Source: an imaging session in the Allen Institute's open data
# One extra step of the water spout switches which motor cortex neurons dominate a drink

In this session a mouse used one neuron in its motor cortex to pull a water spout towards its mouth. It succeeded on 80 of 85 trials, although the neuron was on average no more active than it had been at rest.

The clearest result lies in the surrounding cells, and it comes from an accident of the apparatus. The spout moved in steps of about 0.7 mm. Usually it stopped after nine, enough to earn water, but sometimes it slipped in a tenth before the tongue arrived. One set of neurons dominated drinking after nine steps, and another after ten or more. The two patterns did not overlap on a single drink. Much of what looks like noise in these cells' reward responses follows where the spout stood.

## The circuit and the experiment

The cells lie 125 µm deep in primary motor cortex, in the upper part of layer 2/3. Excitatory neurons in this layer combine input from sensory cortex, frontal cortex and thalamus. They excite one another and the deeper output neurons. In this eight-month-old male mouse they carried the slow calcium indicator GCaMP6s. Activity is given as ΔF/F, the rise in fluorescence over baseline, so that 1.0 means a doubling.

Twenty-seven cells, picked by the experimenter, were imaged about 19 times a second through four minutes of rest and 19 minutes of the task. One was the conditioned neuron, which controlled the spout, or port. Each trial began with the port withdrawing, followed by a tone. Whenever the neuron's fluorescence exceeded a fixed threshold, the port stepped closer, with a delay of about 0.1 s. Brighter fluorescence made it step faster. If it made nine steps within 10 s, the next lick released water and halted it.

At least 5 s then passed before the next trial, which also required the neuron to stay quiet for half a second. The rig logged a trigger for light stimulation in each pause, from about 2.3 s after reward. Whether light was delivered is unknown; the cells showed no clear sign.

In published work on this task, mice get a new conditioned neuron each day and typically raise its activity within tens of trials, while most neighbours change little (Daie and colleagues, bioRxiv, 2026). This mouse's training history is not given. It seemed practised, collecting water a median of 0.09 s after the port arrived. Licks and port steps were measured, but no tongue, pupil or limb tracking was available.

## 1. The task recruits cells that are silent at rest

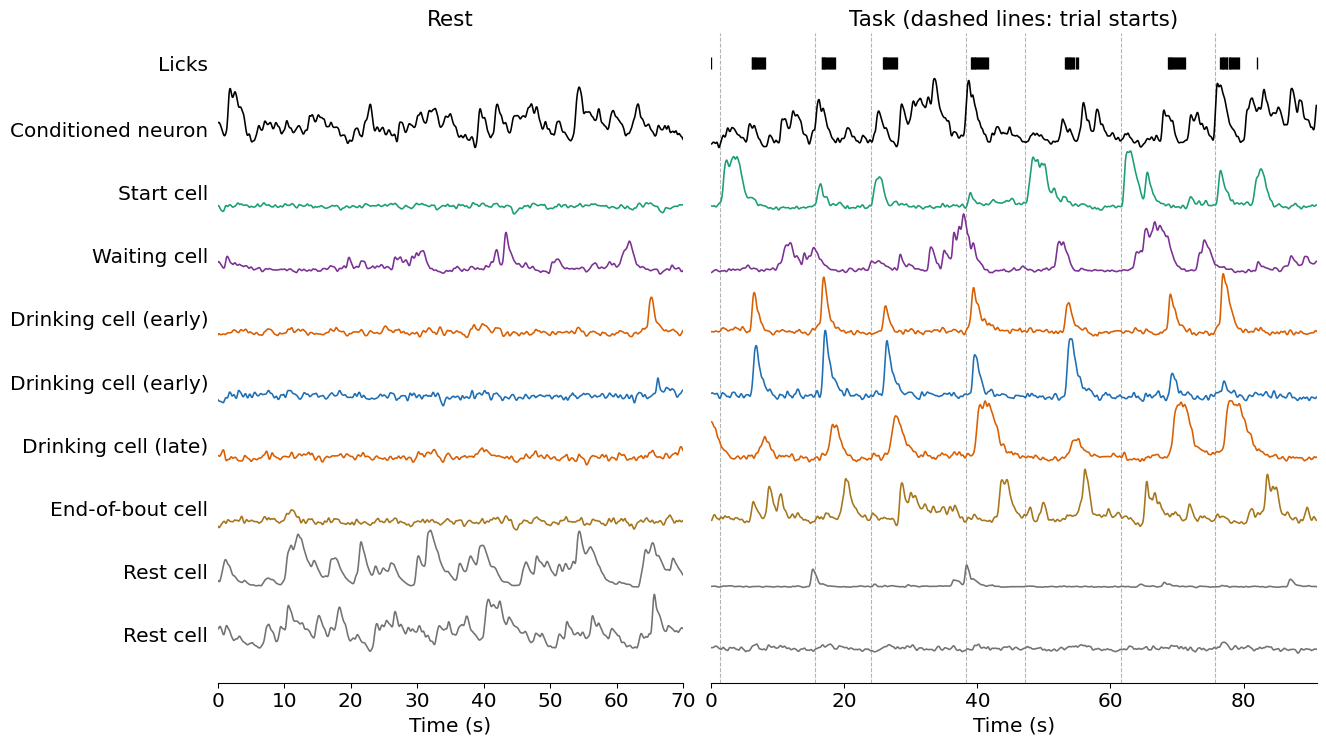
The figure shows nine cells, each on the same scale at rest and early in the task. Sixteen of the 27 cells were nearly silent at rest, spending under 4% of the time above a ΔF/F of 1. In the task the same cells spent 5–40% of the time above that level. Three "rest cells" did the reverse, falling from 55–71% of the time to 11–30%.

Much of this contrast comes from drinking, which drove twelve of the sixteen. A cell's activity at rest said almost nothing about its activity over the whole task (rank correlation 0.08), but it did predict its activity in the pauses between trials (0.5).

The rest cells came back as the session wore on. After the seventh minute, their activity in the pauses was 1.7 to 12 times what it had been earlier. Yet a trial start cut their signal by an average of 60–70% within two seconds, and drinking brought it close to baseline. A change of focus explains this poorly, because the same cells switched on and off within seconds and their neighbours moved the opposite way.

The likely cause is a change of state. Engagement may excite the task cells and, through local interneurons, inhibit the rest cells. The rest cells' return could mean that the mouse relaxed as its thirst eased, a guess without a measure of arousal.

## 2. A drink unfolds as a fixed sequence

A typical drink was a bout of 18 licks lasting 2.3 s. Twelve cells responded strongly to it, and they joined in a set order. Four reached half of their peak within about 0.1 s of the rewarded lick, so their firing began as the mouse was starting to act. Five followed between 0.08 and 0.4 s. Three rose late, between 0.9 and 1.2 s, and stayed elevated for longer when licking went on for longer.

Thirteen unrewarded stray touches, of one or two licks each, partly separate the roles. Two of the earliest cells responded about as strongly to these as to a real drink. Four of the five middle cells gave a tenth or less of their usual response. The start of the sequence therefore seems to accompany reaching for the port, while the middle needs water or sustained licking.

A thirteenth cell, also active at other moments, marked the end of the bout. It rose about 0.26 s after the last lick, and its onset shifted one for one with the length of the bout (slope 0.99).

The simplest account is that successive cells receive motor and sensory signals from successive parts of the act: reaching, contact, rhythmic lapping and withdrawal. The data do not show that the cells trigger one another.

## 3. Less than a millimetre divides the drinking cells into two groups

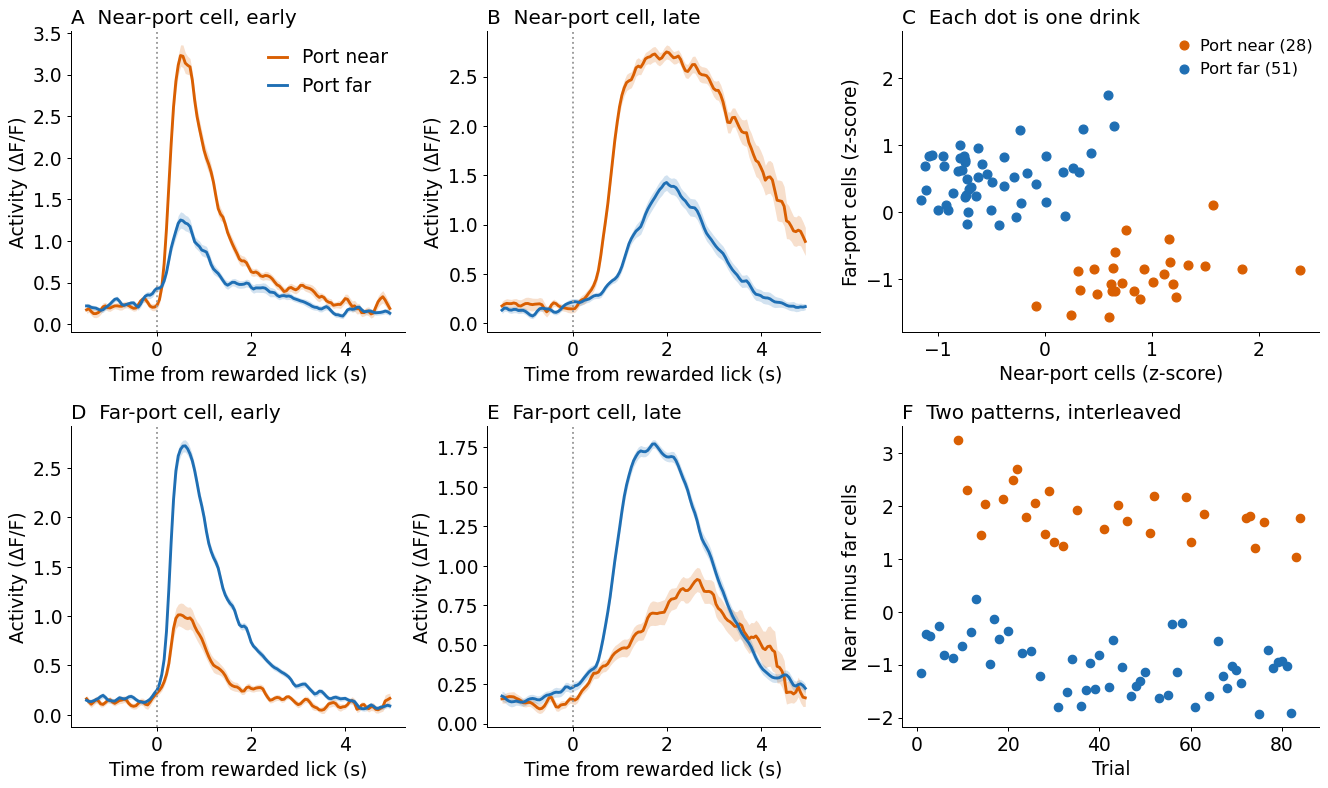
Of 79 fully recorded drinks, 51 followed exactly nine steps, leaving the port "far". The other 28 followed ten or more, which by the step size and the end of the track put the port 0.7–0.8 mm nearer. The extra step came at most 0.14 s before the rewarded lick. The two types were interleaved unpredictably.

Eight drinking cells preferred the near port, with peaks 1.4 to 3.1 times those on far trials. Four preferred the far port, by factors of 1.8 to 5. Both groups had early and late members (panels A, B, D and E). The end-of-bout cell was choosier still: it responded after 82% of far drinks and 7% of near ones. Another cell, which also answered trial starts, did the opposite, rising after about 60% of near drinks and 8% of far ones.

The drinks formed two separate clusters (panels C and F, which use the six clearest near-port cells and the four far-port cells). These emerged from the neural activity alone and matched the step count on all 79 drinks. A readout of the twelve cells, tested on unseen trials, also got all 79 right, and 73 from the first half second alone. The same cells were at chance until half a second before the rewarded lick, so they gave no sign of a state set well in advance.

The mouse drank differently too. Near drinks lasted 2.6 s against 2.1 s, with 20 licks against 17, and the licks came slightly faster.

Three other explanations fit less well. First, extra steps came with stronger bursts of the conditioned neuron, as well as slightly later licks, so the burst might set the pattern directly. Burst size did have a graded relation to the pattern within each trial type (correlations of about 0.4). But on the 62 trials with burst sizes in the range common to both types, the step count still sorted every drink.

Second, the port was probably still moving when the tongue met it on 22 of the 28 near drinks, and on no far drink. Yet the other six near drinks showed the near pattern too.

Third, the brain sat about 1.6 µm differently in depth during the two kinds of drink, which could brighten some cells and dim others. That shift is small beside a cell body and beside severalfold changes in response. On 42 drinks within the same 2 µm band of depth, the separation was again complete.

The shift hints that the mouse held itself differently, and motion tracking failed briefly after half of the near drinks but no far one. The far port was not at the limit of reach, since the tongue sometimes touched it a step earlier. Most probably the two positions call for a different tongue extension or jaw posture, and the cells are tuned to that action or to the touch it produces. Neurons in the tongue and jaw area of motor cortex are known to encode lick direction (Neuron, 2019; PMC6859494). This session suggests a similar sensitivity to distance. With essentially two port positions, smooth tuning cannot be told from a true switch between competing groups.

## 4. Preferences hold while response sizes drift

Eleven of the twelve drinking cells kept a clear near or far preference in both halves of the session; the least selective cell all but lost its own. A readout trained on the first 40 drinks classified all of the last 39 correctly. The order of recruitment was equally steady (rank correlation 0.96 between halves), and the typical cell's timing moved by only 0.02–0.03 s.

Response size was less stable. From the first to the last third of far drinks, five near-port cells and one far-port cell faded to 30–67% of their early responses, while another far-port cell grew by about half. Baseline fluorescence fell only about 7% in the typical cell, so bleaching is an unlikely explanation. Bouts shortened by about one lick, and the brain's depth shifted by 1–1.4 µm.

Over these 19 minutes, each cell's place in the action thus looks fixed, presumably by its connections, while the strength of its drive varies. Declining thirst or a gradually refined way of reaching the port could both do this, and a contribution from focus is not excluded.

## 5. The start of a trial reaches the circuit even when the conditioned neuron fails to answer

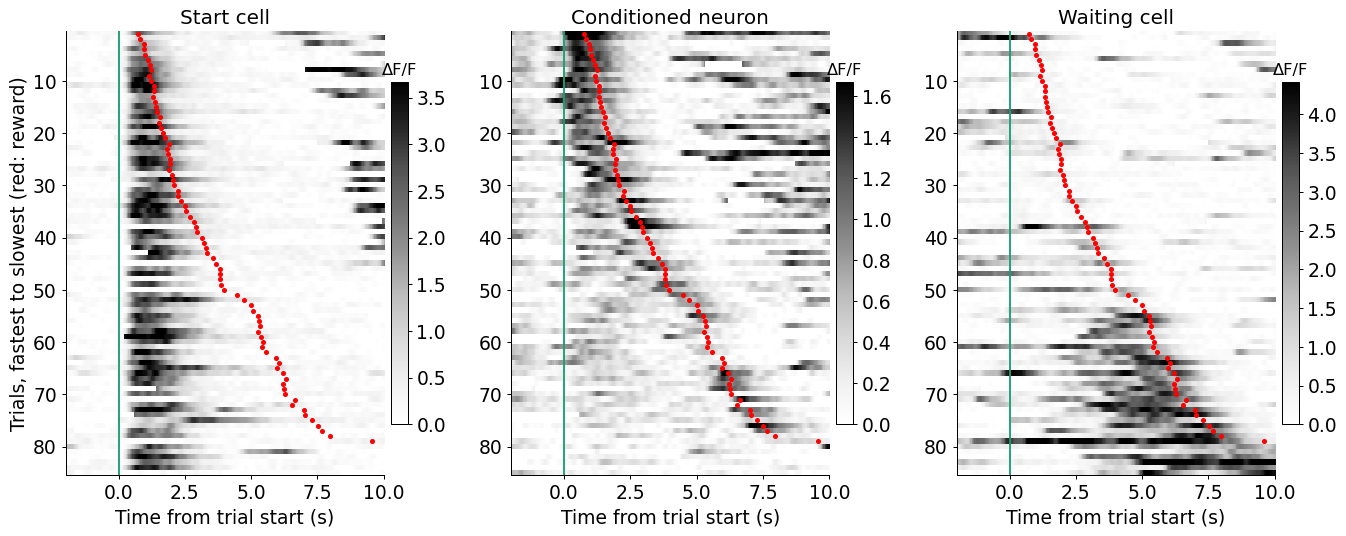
Each row of the figure is a trial, sorted from fastest to slowest. Three "start cells" responded when a trial opened. They began to rise about 0.15–0.2 s after the port started to withdraw. The tone came at 0.18 s, so the withdrawal itself, felt or heard, is the more likely trigger.

The strongest start cell responded on 86% of trials. It and a second cell doubled their responses after the first 15 trials, from 1.0 to 2.1 and from 0.5 to 1.0. That could be learning, or simply settling in.

The conditioned neuron also answered the start, but less dependably. On the 53 trials that began with it quiet, it rose by 0.43 within the first second. After comparable quiet moments at rest or elsewhere in the task it rose by only 0.1–0.2, so this was more than a rebound from enforced silence. The rise did not clearly grow (0.33 early, 0.40 later).

The start registered even on slow trials. In roughly the first second, the conditioned neuron averaged 1.03 on trials finished within 2.5 s and 0.33 on trials lasting over 5 s, as the rules all but require. The two strongest start cells were the same on both kinds (2.10 against 2.05, and 1.41 against 1.37), though the weak third tended to be lower on slow trials.

No neighbour's activity before a trial convincingly predicted its speed, but the conditioned neuron's own did. About 0.6 s separated the required silence from the start, and sometimes the neuron had already resumed firing. Those trials took a median of 1.5 s, against 4.3 s when it was still quiet. The start signal apparently arrived reliably, and speed depended partly on the state in which it found the one cell that mattered.

## 6. Two cells turn on when the reward is overdue

When a trial dragged on, two "waiting cells" became active, with median onsets 2.5 and 3.8 s after the start. Across the 31 trials longer than 5 s, they climbed from about 0.5 at one second into the trial to about 2.3 at four to five seconds. The more reliable one did so on 30 of the 31.

They averaged only 0.3–0.6 at rest and between trials, although they crept up during long pauses. Time without water does not account for their rise. At 8–14 s after the last drink they averaged 2.4 and 2.1 if a trial was dragging on, but 0.9 and 0.4 if none had begun. Two other cells also climbed during slow trials, but were just as active in long pauses. Nor were the waiting cells simply preparing a lick, being weak before fast rewards.

Drinking ended their activity: within two to three seconds of reward they fell from 2.6–3.0 to about 0.5 or less. On the five missed trials they were still at about 2.5 two seconds after the unsignalled deadline.

These cells thus favour a situation in which a trial is open and water has not come. Some neurons in monkey motor and premotor cortex are known to fire more when a trial goes unrewarded (PLoS One, 2016; PMC5001708), and this may be a relative of that signal. More plainly, the mouse may change posture or strategy when its first attempt fails. The two cells were correlated (0.67), which suggests a shared input.

## 7. The conditioned neuron's resting activity was already enough

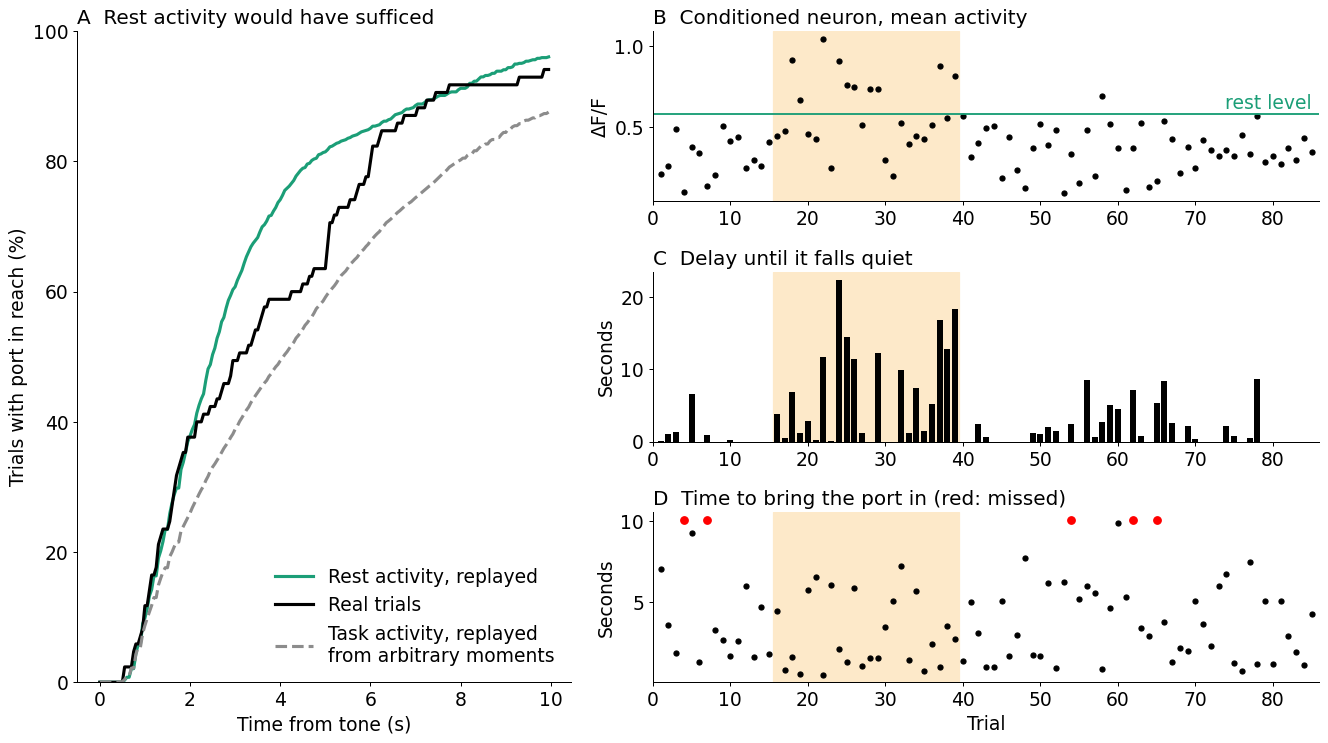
Despite the 94% success rate, the conditioned neuron averaged 0.58 at rest and only 0.45 in the task. Its resting activity can be replayed through a model of the port that closely reproduces the real trial times (rank correlation 0.95). The replay brings the port in on 96% of attempts, in a median of 2.5 s. The real median was 3.1 s (panel A).

The neuron was brighter early in the rest period, and by the second half it was close to its task average. More cautious replays, discounting brightness or using only the later rest period, give slower medians of 3.4–5.0 s. They still succeed on about 90% of attempts. The success rate alone is therefore no evidence of learning here.

The task did give the neuron a rhythm. It rose at the trial start, averaged 0.80 in the second before reward, as the rules demand, and fell to near baseline about two seconds into drinking. Real trial starts beat arbitrary starting points by a little under a second, but not once moments of drinking are left out. The neuron looks like a tonically active cell that is pushed up by the start of a trial and silenced by drinking, perhaps through inhibition recruited along with the drinking cells.

## 8. Surplus activity in the conditioned neuron delayed the next trial

From the first 15 trials to trials 16–39 (shaded in panels B to D), the neuron's mean activity doubled from 0.30 to 0.63, about its resting level. All 24 of these trials succeeded. The median time to bring the port in fell from 3.3 to 2.3 s, a gain too small to separate from trial-to-trial scatter.

Much of the added activity came between trials, where it blocked the next start. The mean wait for the neuron to fall quiet grew from 0.7 to 6.8 s, and once reached 22 s. Waiting consumed 39% of this stretch, and the reward rate slipped from 4.6 to 3.5 a minute, a less certain change. Daie and colleagues report the same side effect, but there it averaged about 1.2 s and reward rates still rose.

Over trials 40–53 the surplus disappeared. The wait fell to 0.6 s, trials stayed as fast, and the rate reached 5.8 rewards a minute. A slump followed, with weak activity during trials, three misses in 13 and 2.9 rewards a minute, before the last 19 trials returned to 5.8. Over the whole session, trial duration showed no trend.

One reading is that reward first raised the neuron's drive indiscriminately, and the cost of waiting then confined it to the trials. Slow swings in the mouse's state would fit as well, particularly given the slump, and these stretches were marked out after the fact.

## What this session adds

In one mouse and a small, hand-picked sample, upper-layer motor cortex contained cells for nearly every phase of a trial: its opening, an overdue reward, the reach, the drink, its end and the pause afterwards. The proportions are not a census, and the traces include some light from surrounding tissue. Shared light, however, could hardly produce opposite preferences and distinct timings among neighbours.

The session also suggests an indirect route by which one neuron can shape its circuit in a brain–computer interface. A stronger burst tended to move the port one step further, the mouse drank differently, and a different set of cells dominated the next two seconds. Such a correlation could be mistaken for a cortical connection, yet here it most likely ran through the apparatus and the animal's mouth.

